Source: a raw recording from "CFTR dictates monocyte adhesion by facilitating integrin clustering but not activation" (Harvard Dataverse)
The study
The authors examine how CFTR, the protein mutated in cystic fibrosis, bears on monocyte adhesion and on integrins, the cells' adhesion receptors.

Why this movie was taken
It is one of many flow-chamber recordings made on three days, with or without the chemokine CCL2 and with 0, 10 or 50 µM CFTR inhibitor, to compare monocyte behaviour under flow. Here there is no CCL2 (inferred from the folder label) and 50 µM inhibitor (compound and timing not recorded). The paper describes a chamber coated with P-selectin and ICAM-1. The monocytes' source is not recorded for this assay. Greyscale is transmitted light with DIC-like relief; nothing is fluorescently labelled, so integrins cannot be seen. Dark bands at top and bottom appear to be channel walls. Flow runs right to left (inferred from motion). There are 30 raw frames, 0.1 s apart (inferred), covering 0 to 2.9 s; about 0.97 µm per pixel (inferred). Shear stress and time since flow began are unknown. 'Adherence' names the assay, not each cell's behaviour. One short field cannot by itself show an effect of the inhibitor.

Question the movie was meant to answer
How do monocytes treated with 50 µM CFTR inhibitor, without CCL2, behave on the coated surface under flow?

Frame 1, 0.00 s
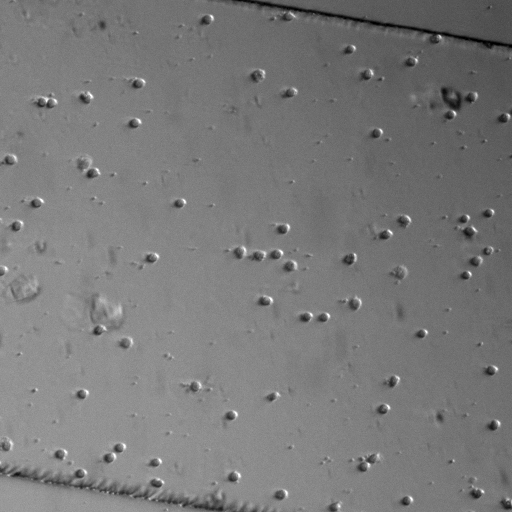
Monocytes are being carried over a surface that mimics inflamed vessel wall. In other work, PSGL-1 on the monocyte's microvilli catches P-selectin through bonds that form and break within fractions of a second, so flow pushes the cell into a slow roll. Firm arrest needs β2 integrins such as LFA-1 to shift from a bent, low-affinity form to an extended one that grips ICAM-1. CCL2, acting through CCR2, is one signal that can drive this shift. Here CCL2 is absent and 50 µM CFTR inhibitor is present, so the recording probes how far cells roll, hold or detach without that added chemokine; one field cannot isolate the inhibitor's effect.

Several dozen monocytes already lie in focus near the coated floor, scattered singly or in pairs and short groups. Most remain compact and round, with little sign of the flattening that follows sustained integrin adhesion. A few look larger and granular, perhaps starting to spread or in poor health, and some have small bodies beside them that could be platelets or cell fragments. Round shape fits both rolling and recent arrest, so this single instant cannot say which cells are moving or which receptors hold them.

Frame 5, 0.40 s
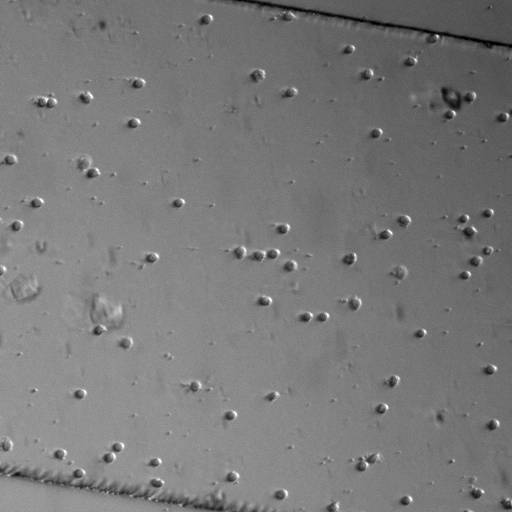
The monocytes divide into slow movers and cells that hold. The cell at the upstream end of a short row closes on its neighbour, drifting downstream by about a quarter of a cell diameter (2.7 µm) in 0.4 s, roughly 7 µm/s, while the next two cells in the row stay put. Other round cells, including some near each wall, creep downstream by about 0.5–2.5 µm. Such slow travel fits rolling, probably on short-lived PSGL-1–P-selectin bonds that form at the front as those at the rear break. Freely carried cells would usually move much faster, although the shear here is unknown and cell rotation cannot be made out.

The larger granular cells and the one fringed by small bodies show no measurable movement, to within about 0.1 µm. They may be held by ICAM-1-bound integrins, by several selectin bonds or by nonspecific sticking; 0.4 s is too short to separate arrest from a pause. None of the in-focus cells clearly detaches, so the surface retains them even without added CCL2.

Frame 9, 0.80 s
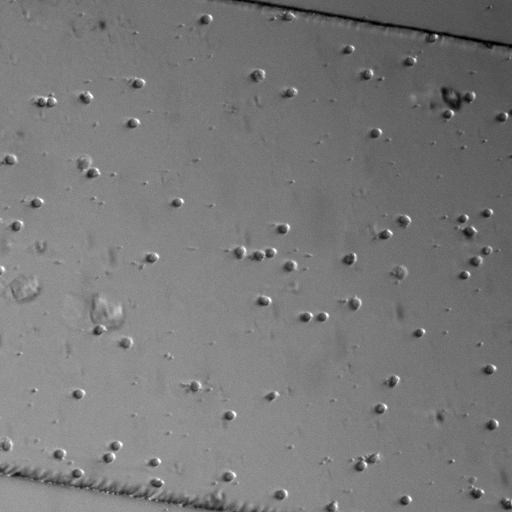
The monocytes keep to two behaviours: some go on slipping downstream while others hold beside them under the same flow. Local bond strength therefore seems to matter more than a field-wide change in force. The roller at the end of the short row advances about 2.7 µm, still roughly 7 µm/s, and now appears to touch its stationary neighbour. It veers slightly sideways, probably because the neighbour's body and disturbed flow steer it past. One round cell near the lower wall gains about 3 µm, more than half of it in a single 0.1 s slip, while most other movers creep only 0.4–1.5 µm, or 1–4 µm/s. This is slow travel. In neutrophils, P-selectin binding can itself extend β2 integrins, which then slow rolling by gripping ICAM-1 (PMC9692129), so the creep may use both coatings rather than P-selectin alone. The spread probably reflects bond number and ligand density.

The granular cells stay put for a second interval, which makes a brief pause less likely but does not show integrin arrest. Of the two closely spaced cells at mid-channel, the downstream one holds and the upstream one creeps at about 1 µm/s. No roller clearly stops, and no held cell clearly lets go.

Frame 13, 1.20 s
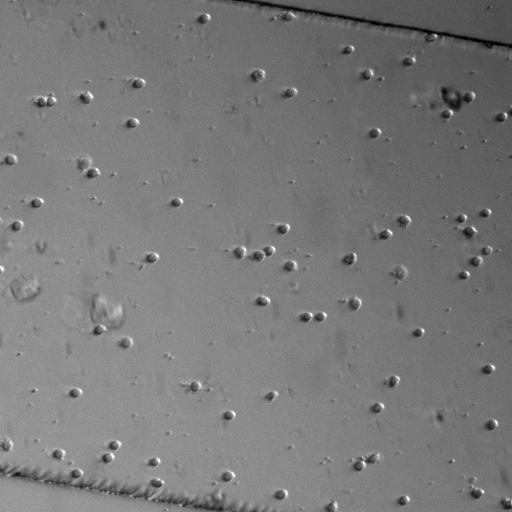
Rolling continues, and its pace differs between cells and can change within one cell. The roller at the end of the short row slows to about half its earlier speed, covering roughly 1.4 µm downstream in 0.4 s, as it edges about 2 µm sideways against its stationary neighbour. Contact probably blocks its path or shelters it from flow. Leukocytes can also bind each other through PSGL-1 and L-selectin, but this movie cannot show that. Two isolated cells in the lower half of the channel instead speed up to about 7 µm/s, so the slowing looks local rather than a drop in flow.

The upstream cell of the mid-channel pair creeps about 2 µm toward its fixed partner, most of it within 0.3 s after a near-pause, so its slow phase was not lasting arrest. Such stop-and-go creep fits a cell on short-lived bonds. The granular cells remain fixed for a third interval, which favours stable attachment without identifying integrins. No tracked cell clearly detaches or spreads.

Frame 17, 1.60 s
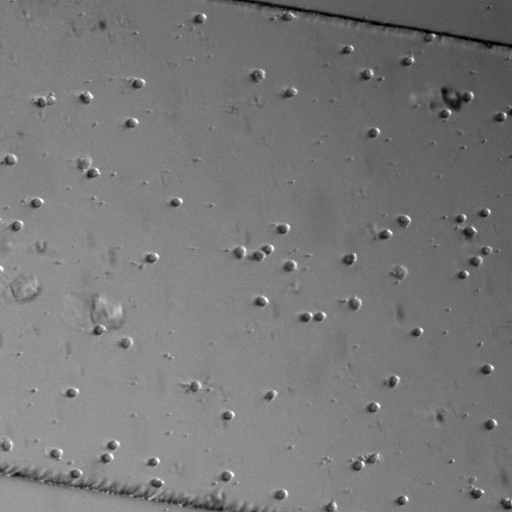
The monocytes keep rolling at individual rates, some smoothly and some in steps. An isolated round cell in the lower half and another near the upper wall each cover about 4 µm in 0.4 s, roughly 10 µm/s. The lower one advances in similar small steps every 0.1 s, which fits many short-lived P-selectin bonds overlapping in time, with stretchy microvillar tethers probably smoothing out each break. The upper one makes almost half its travel in one 0.1 s step and then slows, as expected if it hangs on few bonds at a time. If the shear is very low, weak surface friction could look similar.

Most other movers creep only 0.5–1.5 µm beside them, so bond number or ligand density probably differs between cells. The upstream cell of the mid-channel pair slows to about 0.5 µm, and the roller at the end of the short row keeps edging around its neighbour at about 1.4 µm. Near the downstream end, a cell touching a held neighbour has edged sideways and looks blurred at 1.60 s, perhaps because its grip is loosening. The granular cells do not move. No roller clearly arrests, detaches or flattens, giving no sign yet of a rolling-to-firm-adhesion transition.

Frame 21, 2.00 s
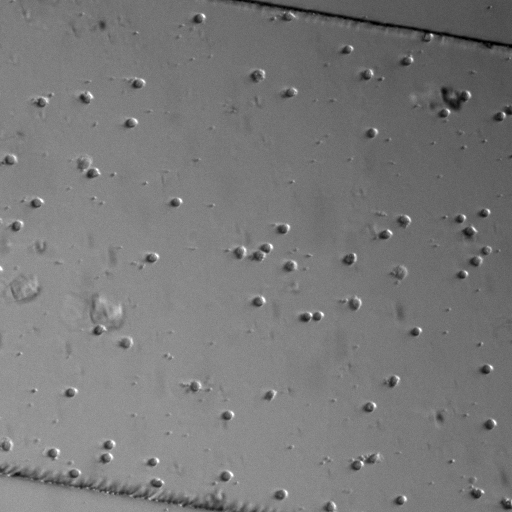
A monocyte lets go. Near the downstream end, a cell that had been resting against a held neighbour since the start vanishes between 1.60 and 1.70 s, while the neighbour and the small bodies beside it stay. Flow probably pulled it off once its few remaining bonds broke together; no lasting recapture is seen nearby. Attachment here is therefore reversible for at least some cells, and detachment is abrupt rather than a gradual speeding up.

Bond strength still seems to set each cell's speed, as two cells near the lower wall show. One creeps past its close neighbour, gaining about 4 µm in 0.4 s (roughly 10 µm/s), while the neighbour gains 0.5 µm. Both should feel similar flow, so the slower cell probably has more or longer-lived bonds, either P-selectin clusters or some ICAM-1-bound integrin. The other quicker rollers cover about 2–4 µm. The upstream cell of the mid-channel pair slips another 2 µm and has almost reached its fixed partner.

A clump of small bodies, perhaps platelets or fragments, lodges downstream of a held cell between 1.90 and 2.00 s, so material is still arriving from the flow. The granular cells stay fixed, and no roller clearly arrests or spreads.

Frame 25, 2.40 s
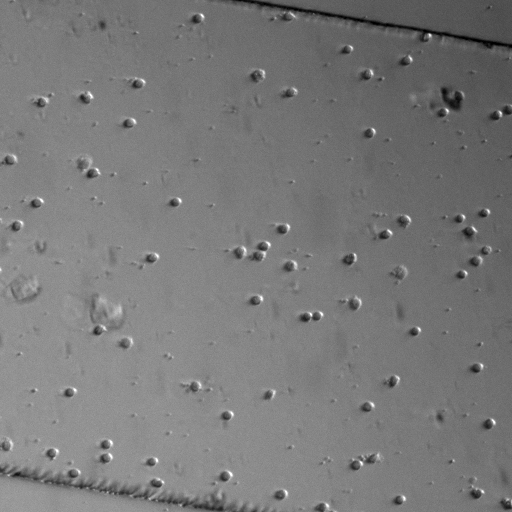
Rolling now shows a visible slip and catch. A round monocyte near the upstream end of the lower half moves only 0.5 µm in the first 0.1 s, then lurches about 9 µm downstream over the next 0.3 s, smeared by its own motion midway and already slowing by 2.40 s. It probably lost one or more load-bearing P-selectin tethers and was caught by new bonds before flow could lift it away. A patch of sparse ligand could give the same lurch. Nearly all other movers still travel in far smaller steps.

It does not slip alone. A cell beside the lower wall lurches about 7 µm, and two toward the upstream end of the upper half about 4–6 µm, all starting at 2.0–2.2 s. The clustering could be chance or a brief disturbance of the flow; because most movers gain under 2 µm and held cells do not move, any disturbance was too weak or local to shift firmly bound cells. One of the slipping cells has a new roller arriving close behind it, which may have nudged it or changed the flow around it.

The mid-channel follower slows to about 0.6 µm as it meets its fixed partner, consistent with blocking, while the end-of-row roller gains about 2.6 µm around its neighbour. The granular cells hold, and no cell visibly flattens.

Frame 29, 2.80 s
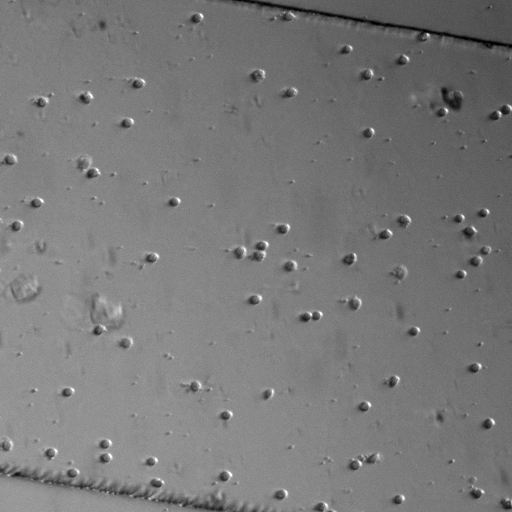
Rolling continues on short-lived attachments, with no sign that the population is shifting to arrest. The fastest tracked monocytes, one in the lower half and one near the upper wall, advance about 3 µm in 0.4 s (8 µm/s), the upper one mostly in a short slip near the end, while most other movers creep 0.5–2 µm and none lurches as several did in the last interval. The cell that slipped furthest is back to about 4 µm/s, so new bonds have taken the load. The mid-channel follower gains only about 0.6 µm now that it touches its fixed partner. It crept as slowly between its earlier bursts, so blocking is possible but not shown. The end-of-row roller still slips about 2 µm around its neighbour, so contact alone does not stop a cell.

The clump of small bodies that lodged downstream of a held monocyte at 2.00 s slides several micrometres away and is gone by 2.80 s, leaving behind a speck that was there before it came. It was probably passing platelets or fragments that stuck for less than a second, not part of that cell, which stays put throughout. The granular cells also hold; the receptors holding them remain unidentified.

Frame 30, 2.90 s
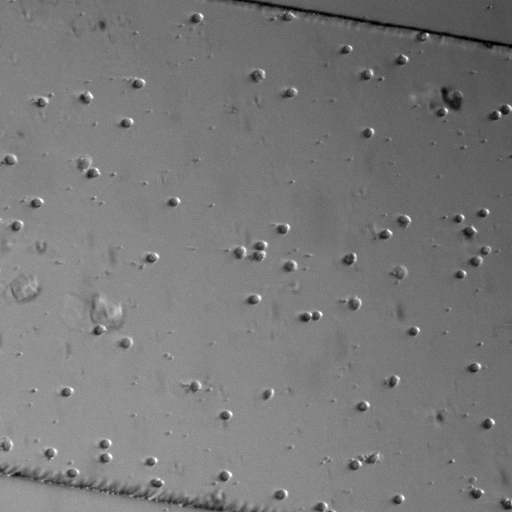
The monocytes end the recording as they began, some slipping slowly downstream and others holding. In this last 0.1 s a few round cells, including one near the upper wall, two in the lower half and the end-of-row cell edging around its neighbour, gain about 0.8–1.4 µm, while most movers gain 0.1–0.5 µm. The granular cells show no measurable movement, the mid-channel follower barely moves, and no cell visibly detaches or flattens.

Over 2.9 s, nearly all monocytes given the CFTR inhibitor without CCL2 therefore stay on the coating, about half of them creeping; one was seen to come off. The creeping is probably rolling on P-selectin, although rotation was never resolved, and at mostly 1–5 µm/s it is slow enough that some ICAM-1 bonds may help brake it. Passage from creeping to firm arrest is not seen, as might be expected if few integrins are activated without chemokine. However, the held cells could already be gripping ICAM-1, and the clip is short. Whether the inhibitor changes this balance needs counts over many untreated and CCL2 fields.

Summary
In other work, PSGL-1 on monocytes catches P-selectin through brief bonds, so flow makes the cells roll, and firm arrest follows when β2 integrins are activated and grip ICAM-1. Here the monocytes stayed in two states. Roughly half held in place from 0.00 to 2.90 s, including the granular cells, moving less than about 0.1 µm. The rest slipped downstream at 0.7–7 µm/s averaged over the movie, with a median near 2.7 µm/s, probably rolling. ICAM-1 slows rolling on P-selectin in neutrophils and HL-60 cells (PMC9692129, PMC10164934), so such slow travel may already involve some integrin. Differences between neighbours point to bond number or ligand density. The end-of-row cell crept up to its neighbour by 0.80 s and edged around it, while the mid-channel follower closed on its partner in bursts and touched it by about 2.40 s. One monocyte detached between 1.60 and 1.70 s, and several slipped and were caught again between 2.0 and 2.4 s. No roller clearly arrested or flattened.

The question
Partly answered. With 50 µM inhibitor and no CCL2, nearly all monocytes in this field stayed on the coating, about half held and half creeping. Comparing 0.00 with 2.90 s separates the two groups; the frames between show that most movers progressed gradually, with occasional lurches and one loss. No change from creeping to firm arrest was visible, as might be expected with little integrin activation. Two untreated fields without CCL2 from the same day look alike, with about 30–45% of tracked bodies creeping at a median near 2 µm/s, whereas in one CCL2 field without inhibitor only about 7% crept. Single short fields cannot show an effect of the inhibitor. In other work, monocytes lacking CFTR activate integrins normally but cluster them poorly (PMC13685610), a defect this movie could not reveal. Nor can it show whether the held cells use integrins, selectins or nonspecific sticking, or whether cells rotate.

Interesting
1. Several held monocytes carry small bodies, often on their downstream side (0.00–2.90 s). These could be platelets, which might strengthen attachment, or membrane fragments from damaged cells. A separate clump lodged near one held cell at 2.00 s and left by 2.80 s, so not every body nearby belongs to a cell. I am moderately sure of the association and unsure of its cause. CD41, membrane and viability labels would help, as would depleting platelets.

2. Neighbours have different effects. One is approached in bursts and touched, one is skirted, and the lost cell shifted sideways beside its partner before disappearing. Contact may shelter a cell, obstruct it or push it into faster flow. The motions are clear, the mechanism is not. Beads of cell size and PSGL-1 or L-selectin blockade could separate flow effects from adhesion.

3. Slips of about 4–9 µm began in four separate cells between 2.0 and 2.2 s, mostly toward the upstream side, while held cells did not move. They may mark tether failure and recapture, sparse ligand, or a brief flow disturbance. I am confident of the slips, but their shared timing could be chance. Faster imaging with flow-tracer beads and labelled P-selectin could test this.

